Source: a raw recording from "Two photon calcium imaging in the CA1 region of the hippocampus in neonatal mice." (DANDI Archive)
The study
The authors image hippocampal area CA1 by two-photon microscopy in unanaesthetised, head-fixed mouse pups aged 5 to 12 days, in most sessions recording spontaneous movements too. They ask how the activity of pyramidal cells and inhibitory interneurons relates to the pup's own movements, and whether that changes with age.

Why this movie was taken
It is one recording of many, not chosen for what it shows, and may be uneventful. It shows spontaneous activity in CA1 stratum oriens of a postnatal day 7 GAD-Cre pup (200206_200213). GCaMP6s (grey, brighter when calcium rises) is virally expressed in both pyramidal cells and interneurons; the tdTomato channel that identifies interneurons is not shown. One panel, 1 µm per displayed pixel (nominal), about 380 µm across. The clip runs 0 to 59.36 s in 168 frames, about 0.36 s apart, each averaging 3 raw frames (about 8.4 Hz), so faster changes are blurred. No stimulus is given. Recorded movements: startles at 7.8, 19.0 and 23.6 s; complex movements at 9.7-11.7, 24.8-28.4, 40.1-45.2 and 47.2-48.4 s; a twitch at 55.8 s. Motion-corrected by the authors, edges trimmed, lightly smoothed, fixed contrast, no bleaching correction. Body movements can shift the focal plane, and the picture may be rotated or mirrored.

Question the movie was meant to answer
Which cells change in brightness, when, and how does this relate in time, if at all, to the pup's movements?

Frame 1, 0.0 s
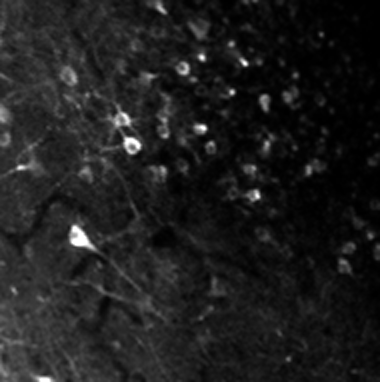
This is stratum oriens of CA1 in a week-old mouse, where GABAergic interneurons lie among the basal dendrites of pyramidal cells and incoming axons. When a neuron fires, calcium enters through voltage-gated channels and GCaMP6s brightens, then fades over a second or more, so the signal lags and smooths the spikes. At this age, twitches and startles are known from other work to send sensory feedback to the hippocampus, often followed by bursts of CA1 activity. The recording asks which cells join such bursts here, and whether they follow the pup's movements.

The sparse, large cells with long processes, such as the tapering soma beside the dark, probably vascular, channels and the adjacent pair with several dendrites, are probably interneurons; without tdTomato this is a guess from shape. The crowded small somata probably belong to the edge of the pyramidal layer, cut obliquely. Many cells appear as rings because GCaMP is largely kept out of the nucleus. Diffuse signal between the large cells comes from neuropil.

The pup has no recorded movement yet, and the first startle is nearly 8 s away. A few somata are already bright, but one frame cannot separate recent firing from strong expression, so this serves as a provisional baseline.

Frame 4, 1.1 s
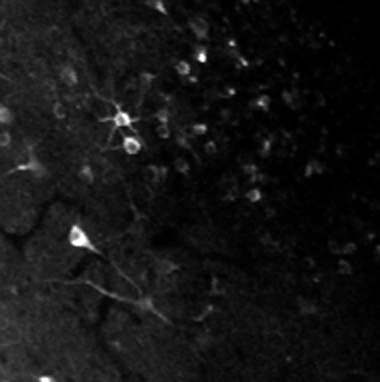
Much of the network is probably coming down from a burst that began before the clip: the neuropil and many small, presumed pyramidal somata dim together over about a second, a plausible pace for GCaMP6s decay as calcium is cleared. The first frame therefore probably caught raised activity and is a poor baseline.

A few cells run against this trend. The upper cell of the adjacent pair brightens by 0.7 s, with its radiating dendrites standing out, while its partner does not. The multipolar cell below the tapering soma and its long dendrite brighten by 0.4 s, then fade slightly, and one small soma near the pyramidal layer also brightens early. These may be interneurons firing on their own schedule, but a small focal shift could also explain them, since faint new rings appear and some somata change outline. That shift explains the broad neuropil dimming less well. No movement is recorded here, so none of this can be tied to a startle or twitch.

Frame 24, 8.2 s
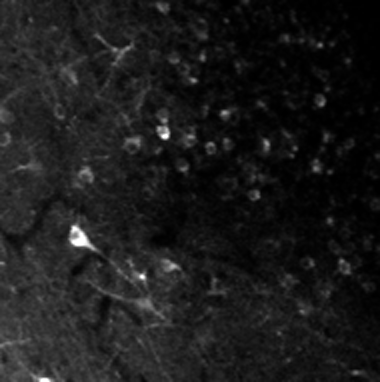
The network first falls quiet and then enters a new burst that starts well before the recorded startle. Between 1.1 and 3.6 s, the adjacent pair, the tapering cell, the small somata and the neuropil all dim, supporting the earlier reading of a burst ending before much new firing. By 4.3 s, a soma near the tapering cell's dendrite lights up with its processes, and the multipolar cell's dendrites brighten next, while most of the field stays dim. These are probably interneurons active outside a network burst.

By 6.4 s, about 1.4 s before the startle at 7.8 s, the tapering cell, the neuropil and the small, presumed pyramidal somata are rising together, and one small soma beside the pair flares by 7.1 s. Neuropil then levels off and takes a second step up at 8.2 s, just after the startle, so feedback could add to the burst but not begin it. The pair's upper cell, bright at 1.1 s, stays dim, so membership probably differs between bursts. The branched processes newly visible at 8.2 s could instead reflect a focal shift during the startle.

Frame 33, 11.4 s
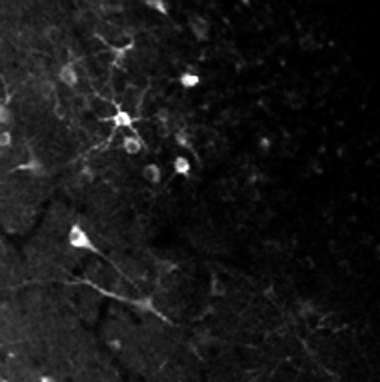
After the startle the burst grows to its peak, and as the small cells then wane, a few large cells, probably interneurons, become strongly active around the complex movement that starts at 9.7 s. Neuropil is highest from 8.5 to 9.2 s and the small, presumed pyramidal somata at 9.2 to 9.6 s, and both have faded by 11.4 s. That peak leaves time for startle feedback to enlarge the burst, but it comes too early for the complex movement to have driven it. The round soma toward the pyramidal layer is already bright at 9.6 s, about when that movement begins. The pair's upper cell is bright by 10.0 s, dendrites included. It brightens further by 11.4 s along with, more modestly, its partner and, abruptly after 10.7 s, a compact soma above the round one. The tapering cell stays bright.

The movement also complicates this: tissue smears at 9.2 and 10.3 s, and new rings and processes suggest a shifted plane. The upper cell's sudden appearance, and some loss of small somata, may therefore be focal; its earlier dimness at 8.2 s is weaker evidence for changing burst membership than I said. The continued rise between the sharper views at 10.7 and 11.4 s better supports real calcium entry, possibly driven by movement feedback or by the preceding burst.

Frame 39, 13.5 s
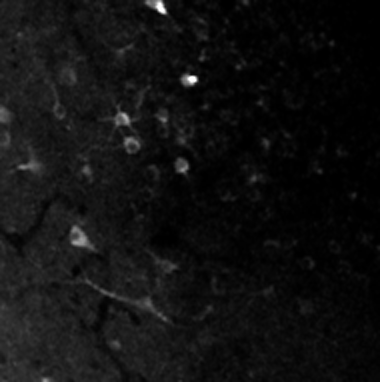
The active cells mostly stop firing, or fire much less, as the complex movement ends at 11.7 s, and their calcium is cleared over the next two seconds with no recorded movement to renew it. The pair's upper cell, the tapering cell and the round soma toward the pyramidal layer all fade steadily from 11.4 to 13.5 s, a graded decline that suits GCaMP6s decay better than a sudden focal shift. In the upper cell, the long dendrites fade almost from view while the soma remains visible; thin processes probably clear calcium faster, having more membrane per volume.

Not every cell follows in step. The pair's lower partner and the compact soma hold their signal until about 12.1 s before they too decline, the compact soma still being bright at 13.5 s. A cell at the upper edge climbs until about 12.8 s, over a second after the movement ends, and has barely begun to fade, perhaps through continued firing. The fine processes lost abruptly between 11.4 and 11.7 s probably left focus as the pup settled. The timing fits movement-related drive, but also a burst simply running down.

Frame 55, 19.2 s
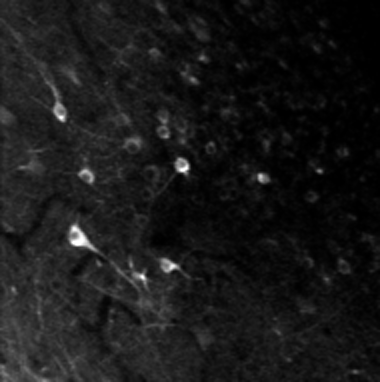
CA1 stays mostly quiet for about five seconds without recorded movement, then a new burst begins about half a second before the 19.0 s startle. Until 18.1 s the pair's upper cell, the compact soma and the upper-edge cell keep fading, as expected if firing has stopped and calcium is being cleared. The quiet is not complete: neuropil lifts slightly and briefly near 14.6 and 17.1 s, and single cells flare, including a small soma beside the pair that brightens by 14.6 s and then decays.

By 18.5 s neuropil and the cell with a long process nearer the upper edge are rising, and the tapering cell follows strongly by 18.8 s. The round soma joins abruptly by 19.2 s with the soma near the tapering cell's dendrite. The tapering cell and round soma keep their outlines, supporting real calcium entry. Because the rise comes first, feedback from the scored startle cannot have started this burst, though it could sustain it. The plane has also shifted by 18.5 s, since the multipolar cell's dendrite nearly vanishes while new processes appear. The upper cell's absence is therefore uninformative, and a small unscored movement before the startle remains possible.

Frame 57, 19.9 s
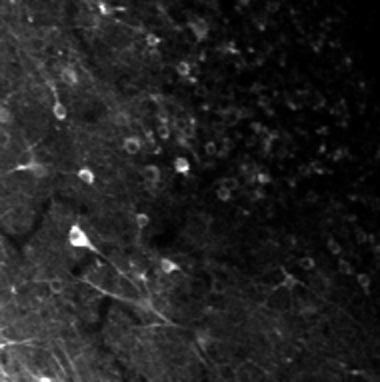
The burst that began before the startle now spreads from a few large cells into the wider network. Neuropil climbs most steeply between 19.2 and 19.9 s across the field, and by 19.9 s many more small, presumed pyramidal somata stand out in the crowded layer. A small soma on the pyramidal-layer side of the tapering cell lights up by 19.5 s with a short process. The tapering cell stays near the display ceiling, as GCaMP6s would if it were still firing or had only just stopped. This steeper phase, 0.5 to 0.9 s after the startle, leaves time for sensory feedback to add drive, though recurrent excitation could also spread a burst already under way.

Part of the change is probably tissue settling after the startle. The multipolar dendrites return, the round soma loses sight of its process, and the cell with a long process near the upper edge keeps its process but dims. The star-shaped cell that emerges by 19.9 s, thin processes included, could be newly active or newly in focus. Broad neuropil brightening is harder to explain by focus alone, so network activity remains the better overall reading.

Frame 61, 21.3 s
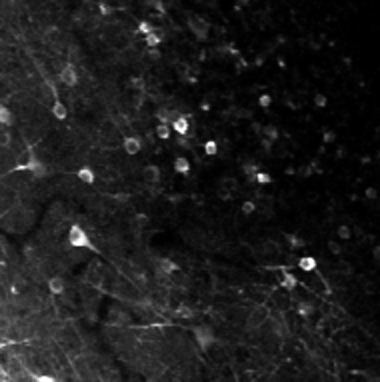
As the network-wide burst runs down, individual cells take over, each firing at its own moment rather than together. Neuropil fades across the left and lower field, and the tapering cell and multipolar dendrites dim, as expected when shared input weakens and calcium is cleared. Meanwhile, two small somata near the compact soma brighten by 20.3 s. A ring beside the star-shaped cell climbs steadily from 20.3 to 21.0 s, and another small soma near that first pair flares only at 21.3 s. Several of these cells were already visible as dim rings in place, so calcium entry explains their rise better than focus does.

These cells join 1.3 to 2.3 s after the startle, with no new movement recorded, which suits lingering recurrent excitation or spontaneous firing better than immediate sensory feedback. The fine, branching processes around the star-shaped cell appear rather abruptly at 21.0 s and its arms change shape, so a focal shift probably contributes there, though active neurites may also be brightening.

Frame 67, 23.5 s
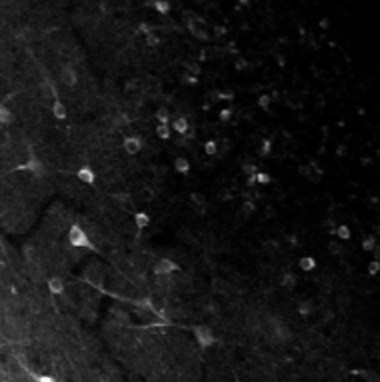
CA1 keeps quieting between movements, but it does not fall silent: a few cells start firing on their own before the next startle at 23.6 s. Neuropil and most somata active after the last startle dim over these two seconds, including the adjacent pair and the small somata near the compact soma, as expected when firing stops and calcium is cleared.

Against this decline, the small soma on the pyramidal-layer side of the tapering cell, which had lit up at 19.5 s and since faded to a dim ring, brightens sharply between 22.7 and 23.1 s along with its short process. A small soma in the pyramidal layer flares by 22.7 s, and others beyond the pair brighten slightly. These rises precede the startle, so its feedback cannot cause them; they probably reflect spontaneous firing or the first recruits of another burst.

The multipolar cell's dendrites brighten by 22.0 s while the fine processes around the star-shaped cell fade. Real dendritic calcium is possible, but a slow focal drift probably contributes to both changes.

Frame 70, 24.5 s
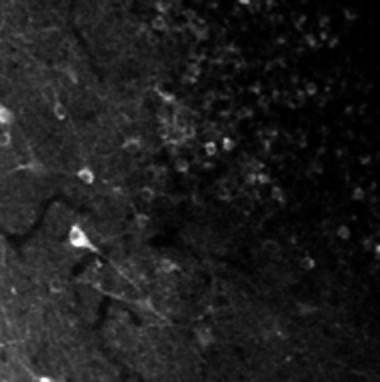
The startle at 23.6 s is followed by a gradual rise in network activity, and the order leaves room for sensory feedback to help drive it. The tapering cell changes little at 23.8 s, then brightens by 24.2 s and again by 24.5 s without changing outline, which supports real calcium entry. Neuropil climbs in step with it, faintly by 23.8 s and clearly by 24.2 s, and a small soma near the pyramidal layer, faint at 23.8 s, is bright by 24.2 s. This recruitment is slower than at the 19.0 s startle and precedes the complex movement recorded from 24.8 s.

The small soma that flared at 23.1 s fades steadily with its process as the network rises, so that firing was more likely solitary than the start of this burst.

Tissue shift confuses much of the rest. By 24.5 s fine branches replace a cluster of rings and the lowest multipolar cell loses its dendrites, so the many new small profiles in the crowded layer are not reliable evidence of recruitment.

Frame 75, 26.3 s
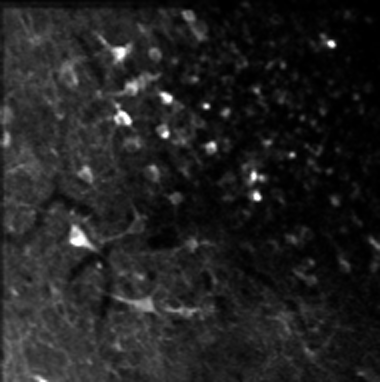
Individual neurons join the burst one after another around the start of the complex movement at 24.8 s, so recruitment is staggered rather than a single synchronous volley. A spindle-shaped cell above the ring cluster, probably an interneuron, is rising from 24.2 s and bright by 24.9 s. It starts before this movement, so the burst already under way or the preceding startle is a likelier drive. Two neighbouring small somata at the pyramidal layer follow in turn. The first is already bright at 24.9 s, too soon for this movement's feedback; the second rises from 25.2 s and is bright by 25.6 s, late enough for feedback to contribute. The pair's upper cell appears as a ring that climbs from 25.2 to 25.9 s and is very bright by 26.3 s, while the tapering cell stays near the display ceiling.

The multipolar cell near the upper edge appears with its dendrites by 25.2 s, so activity and focus are mixed there. By 26.3 s the tissue has clearly shifted: those dendrites and the tapering cell's long dendrite vanish as other processes appear, so the upper cell's last jump and other changes first seen then are unreliable.

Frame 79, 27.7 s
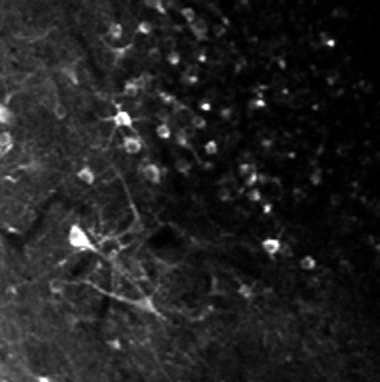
Late in the complex movement, the burst is still passing from cell to cell as its shared drive weakens. The pair's upper cell, with its short radiating dendrites, is at its brightest by 27.0 to 27.4 s. The paired small somata at the pyramidal layer fade from 26.7 to 27.7 s, and neuropil dims over the left field from 27.0 s, as calcium is cleared. Meanwhile, an isolated soma below that layer, not visible at 26.3 s, appears as a dim ring by 27.0 s and is close to the display ceiling by 27.4 s. The ring-shaped lower cell of the pair stays dim until 27.0 s, then brightens most by 27.7 s, so it joins about a second after its upper neighbour. Since these two were visible in place first, renewed firing probably explains their rises, driven by movement feedback or residual recurrent excitation. The tapering cell stays bright, suggesting continued firing.

The plane shifts between 27.0 and 27.4 s: rings near the upper edge appear abruptly, and fine branches emerge beside the tapering cell. These branches brighten further by 27.7 s, so dendritic calcium may contribute, but focus cannot be excluded.

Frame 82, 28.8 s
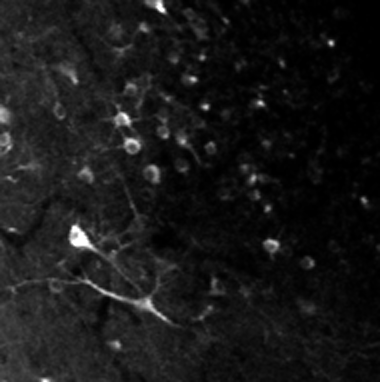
The burst is now running down across most of the network, and the decline starts before the complex movement ends at 28.4 s, so the end of movement feedback cannot be what began it. Many small, presumed pyramidal somata dim step by step from 27.7 to 28.8 s in stable positions, as does the isolated soma below the layer that flared at 27.4 s, and neuropil fades with them. That graded loss suits calcium clearance after firing falls off.

A few cells go against it. The ring-shaped soma beside the cell with short radiating dendrites stays bright while its neighbours fade, suggesting continued firing. A small soma deep in the pyramidal layer emerges at 28.1 s and brightens by 28.8 s, and the cell at the upper edge brightens by 28.4 s.

The lower multipolar cell's dendrites grow brighter and longer as the fine branches beside the tapering cell disappear, so the plane is probably drifting back as the pup settles; dendritic calcium there remains uncertain.

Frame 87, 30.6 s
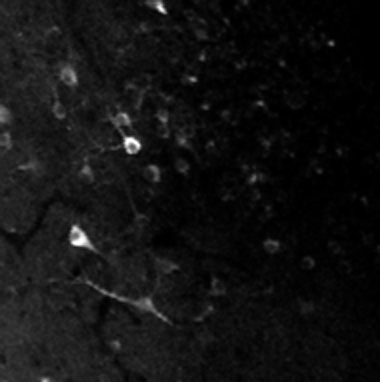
CA1 settles into quiet after the complex movement, except for one cell that fires anew as its neighbours wind down. The ring-shaped lower cell of the pair brightens sharply between 28.8 and 29.1 s, together with a side dendrite, then fades only slightly by 30.6 s. It keeps its outline, so a fresh burst of spikes is likely. Since this comes about 0.4 to 0.7 s after movement ends, late feedback, residual recurrent input or intrinsic firing could all drive it. Its radiating upper neighbour, already fading before the movement ended, keeps falling through this flare, so the two do not share one firing pattern.

Elsewhere, neuropil, small presumed pyramidal somata and the round soma near the layer lose signal gradually, as expected when calcium is cleared with little new firing. The tapering cell falls slowly from the display ceiling and its distal dendrite fades earlier than its soma, fitting faster clearance in thin processes. A slow focal drift also contributes: the soma toward the upper left changes from a smear to a ring, so its apparent brightening is unreliable.

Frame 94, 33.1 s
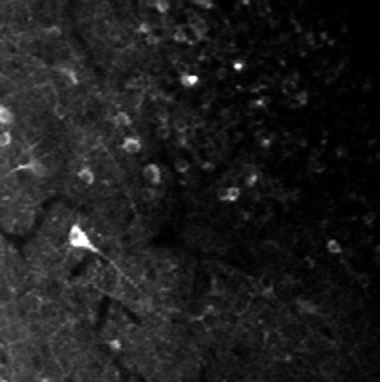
CA1 finishes winding down, then starts a new burst with no movement recorded for about 4 s, so feedback from a scored movement is an unlikely trigger. Until 32.0 s, the tapering cell and the ring-shaped soma that fired last lose signal as calcium is cleared, although softer focus at 32.0 s exaggerates the low point. By 32.3 s the tapering cell, with its outline kept, the neuropil across the field and a small soma at the pyramidal layer all rise together. A second, deeper soma follows by 32.7 s, the compact soma climbs from 32.3 to 33.1 s, and neuropil is still rising at 33.1 s. The common start suggests shared recurrent or incoming excitation rather than one visible cell leading the rest. The ring-shaped soma keeps fading, so it has not visibly joined.

The plane also shifts: the multipolar cell's dendrites disappear by 33.1 s while the tapering cell's distal dendrite emerges from 32.3 s. The brighter arms of the branched cell near the field's edge and many new rings may therefore reflect focus, and a small unscored movement remains possible.

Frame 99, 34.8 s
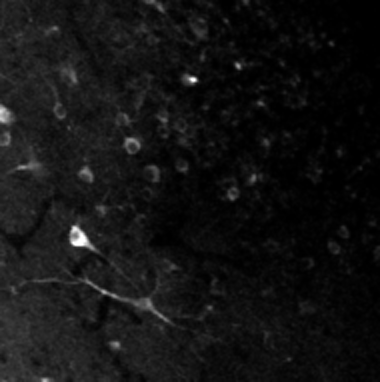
The movement-free burst peaks about a second after it began and then runs down by itself, so the network can start and end such events without a scored movement. Neuropil is highest at 33.1 to 33.4 s, then fades across the field to 34.8 s, along with most small, presumed pyramidal somata, as firing falls and calcium is cleared. One of the paired somata near the pyramidal layer brightens until 33.4 s and holds to 33.8 s before fading too, probably a late recruit. The tapering cell's soma remains near the display ceiling while its distal dendrite fades after 33.8 s, again fitting faster clearance in thin processes.

The multipolar cell goes against this decline: its dendrites return step by step from 33.4 s and its soma sharpens. Since the tapering cell's dendrite recedes and new rings emerge, the plane is probably drifting back, although the cell may also be firing. A small branched cell appears abruptly at 34.1 s, then weakens, so activity and focus cannot be separated there.

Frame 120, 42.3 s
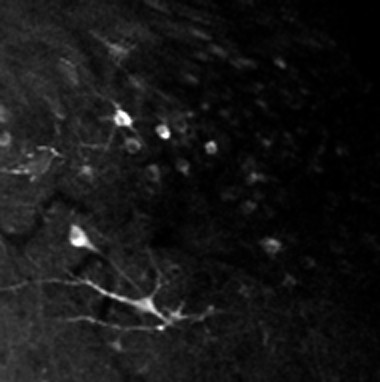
CA1 stays mostly quiet at first, then network activity builds slowly for about two seconds before the complex movement that starts at 40.1 s, so that movement's feedback cannot have started it. At 37.3 s, the soma near the tapering cell's dendrite brightens, as it did at 4.3 and 19.2 s, and the small pyramidal-layer soma that flared at 22.7 s flares again, then fades by 39.8 s. The tapering cell dims until 37.3 s but is rising by 38.4 s, together with neuropil and many small somata, and this slow rise levels off at about 40 s.

Once the movement begins, neuropil gains no more and slips back by 42.3 s, while a few cells fire strongly in turn. A small soma beside the pair, only a dim ring at 40.9 s, is near the display ceiling by 41.2 s. Another small soma and the pair's upper cell, with its radiating dendrites, follow by 41.6 s. These rises come 1.1 to 1.5 s after movement onset, late enough for feedback to contribute. The upper cell's place held a dim ring before, so calcium entry is likely, but smeared upper tissue and newly revealed multipolar branches at 42.3 s show that focus also shifted.

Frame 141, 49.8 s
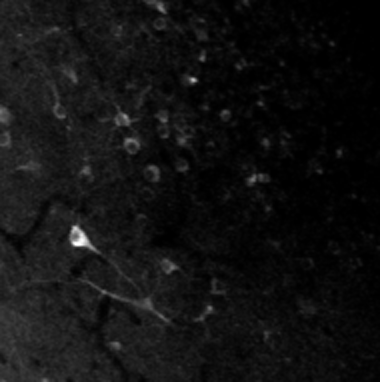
CA1 is active in two waves within the first complex movement and produces a smaller burst with the second, and the second fits movement-related drive best. Neuropil rises at 42.7 to 43.4 s, and the ring-shaped lower cell of the pair brightens strongly by 43.4 s, about two seconds after its upper neighbour. Neuropil then falls until 44.1 to 44.4 s although the movement continues, and rises again with the tapering cell at 44.8 s, just before the movement ends at 45.2 s. Drive to the network therefore waxes and wanes during one movement. Most signals then decline as calcium is cleared.

The network is near its low point at 47.3 s, just after the next movement starts at 47.2 s. By 47.6 s neuropil, the tapering cell and the compact soma are rising, and by 48.0 to 48.3 s a few small somata at the pyramidal layer flare and the upper cell relights with its dendrites. A delay of about 0.4 s leaves time for sensory feedback, though chance timing remains possible. The lower cell hardly responds, so these neighbours again differ in recruitment. By 49.8 s most signals have declined.

The multipolar cell's lost lower branches and a star-shaped cell seen only briefly probably reflect focal shifts.

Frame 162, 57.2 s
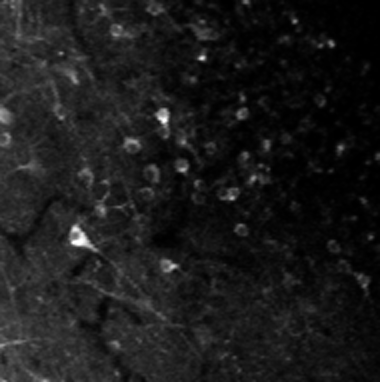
CA1 winds down to a quiet state, then produces two bursts, only the second of which has a recorded movement close to it. The tapering cell, the pair and neuropil fade until 52.3 s as calcium is cleared, but the small pyramidal-layer soma that flared at 22.7 and 37.3 s flares once more at 50.1 s, mostly alone. From 52.6 s, over 4 s after the last scored movement, neuropil and scattered small somata rise, and by 53.3 s the soma near the tapering cell's dendrite is near the display ceiling. That cell can thus fire alone, as at 4.3 s, or with the network. Its signal and neuropil fall again by 54.7 s.

The next burst is already starting at 55.5 s, when the pair's lower cell and the round soma begin to brighten in place. By 55.8 s, the time of the twitch, both and several small somata are bright, so firing probably began with or just before the twitch rather than after its feedback. Neuropil rises more slowly, and by 56.9 s the upper of two stacked somata flares as its lower neighbour barely changes. This later spread fits sensory feedback or recurrent excitation.

The small branched cell replacing a ring with a process, and the multipolar cell's fading dendrites, probably reflect focal shift.

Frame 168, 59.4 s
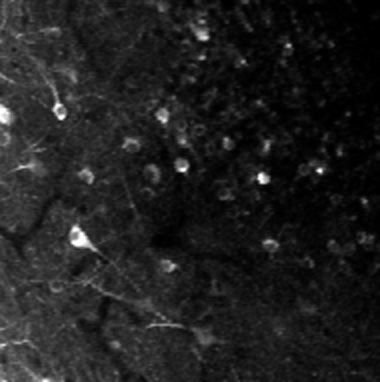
The burst around the twitch is still building when the recording stops: neuropil and the small, presumed pyramidal somata climb without a break from 57.2 to 59.4 s, and the tapering cell brightens with them, even as some earlier members fade. One pyramidal-layer soma brightens by 57.6 s and holds near the display ceiling from 57.9 s, suggesting repeated firing, and a second, deeper one joins by 58.3 s. The soma near the tapering cell's dendrite peaks at 57.6 to 57.9 s and then fades, in line with calcium clearance, and the upper stacked soma dips but stays bright.

The cell with a long process toward the upper edge stays a dim ring until 58.3 s, then flares with that process at 58.6 s and declines slightly. Extra arms appear on the branched cell at the field's edge in the same step, so focus may contribute, but the ring held its place and real firing is likely. An isolated soma below the pyramidal layer joins only in the last frame. At almost 3 s after the twitch or later, recurrent or incoming drive suits these cells better than direct feedback. The multipolar cell's sharpening dendrite, as the small branched cell fades, probably marks plane drift.

Over the clip, bursts occurred both near and away from movements, with changing membership, so movement may promote them but is not required.

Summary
CA1 cycles between network bursts and quieter periods in which scattered neurons fire alone. Spikes admit calcium, GCaMP6s brightens, and clearance dims it; clear single-cell declines lost half their signal in about 1.3 to 2.4 s. A burst was probably ending at 0 s. Others rose from about 6.4 s (with a second step at 8.2 s), 18.5, 24.2, 32.3, 42.7 (again at 44.8), 47.6 and 52.6 s, and from about 55.5 s until the clip ended; a slower rise ran from 38 to 40 s. Neuropil, the tapering cell (probably an interneuron) and changing sets of small, presumed pyramidal somata brightened, many cells joining one after another over one to three seconds. Neighbours often differed: the two cells of the adjacent pair followed separate time courses at 26-30, 41-44 and 48 s. Activity fell at 27.7-28.4 and 43.4-44.4 s while movement continued, and bursts near 32-33 and 53 s arose without a scored movement. The network can thus probably start and end bursts without movement, through recurrent excitation or incoming input. The plane shifted repeatedly, so cells that appeared or vanished abruptly are weak evidence of firing.

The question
Partly answered. The tapering cell, neuropil and many small somata brighten in most bursts, while other cells join only some. Network brightness was higher in the 1.5 s after movement onset than in the second before for seven of eight movements; shifting the onsets in time almost never gave so large an average, so some link is likely in this minute. Direction is another matter. Activity was already rising about 1.4 s before the 7.8 s startle, 0.5 s before the 19.0 s startle, two seconds before the 40.1 s movement and just before the 55.8 s twitch, so feedback from those movements could add drive but not begin it. Rises that followed onset, at 24.2 s (startle at 23.6 s) and 47.6 s (movement at 47.2 s), leave time for feedback; evoked early sharp waves in neonatal rats peak about 0.19 s after a somatosensory stimulus, and such waves can also occur without movement (PMC10217913). Eight events, possible unscored movements, focal shifts, 0.36 s sampling and the hidden tdTomato channel prevent firm onset times or a pyramidal-interneuron comparison.

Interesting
1. The tapering cell tracks the network closely but does not visibly lead it: at 6.4, 32.3 and 47.6 s it and the neuropil rise in the same frame. A hub role, shown for some early-born CA1 interneurons in neonatal slices (PMC7486410), is therefore not supported here, though 0.36 s sampling could hide a lead. Confidence is moderate; strong expression and display saturation exaggerate its prominence. Confirm its identity with tdTomato, image faster, then stimulate or silence it alone.

2. Activity can fall before complex movements end (27.7-28.4 and 43.4-44.4 s) and rise again within one (44.8 s). Feedback inhibition, synaptic depression or sensory input that comes in pulses could explain this. Confidence is moderate for the time course, low for the cause. Align many movements of different durations to unsaturated, focus-corrected signals, and test local GABA-A receptor block, bearing in mind that GABA is still thought to be partly excitatory early after birth (PMC11489827).

3. Some cells fire mostly alone yet can join bursts. One small pyramidal-layer soma flared in quiet periods at 22.7, 37.3 and 50.1 s but also rose with the network near 26 s; the soma near the tapering cell's dendrite fired alone at 4.3 s and with bursts at 19.2, 53 and 57.6 s. Their excitability or inputs may be partly independent of the network. Confidence is moderate for the timing, low for the cause. Longer recordings with targeted patch clamp would separate intrinsic from synaptic drive.

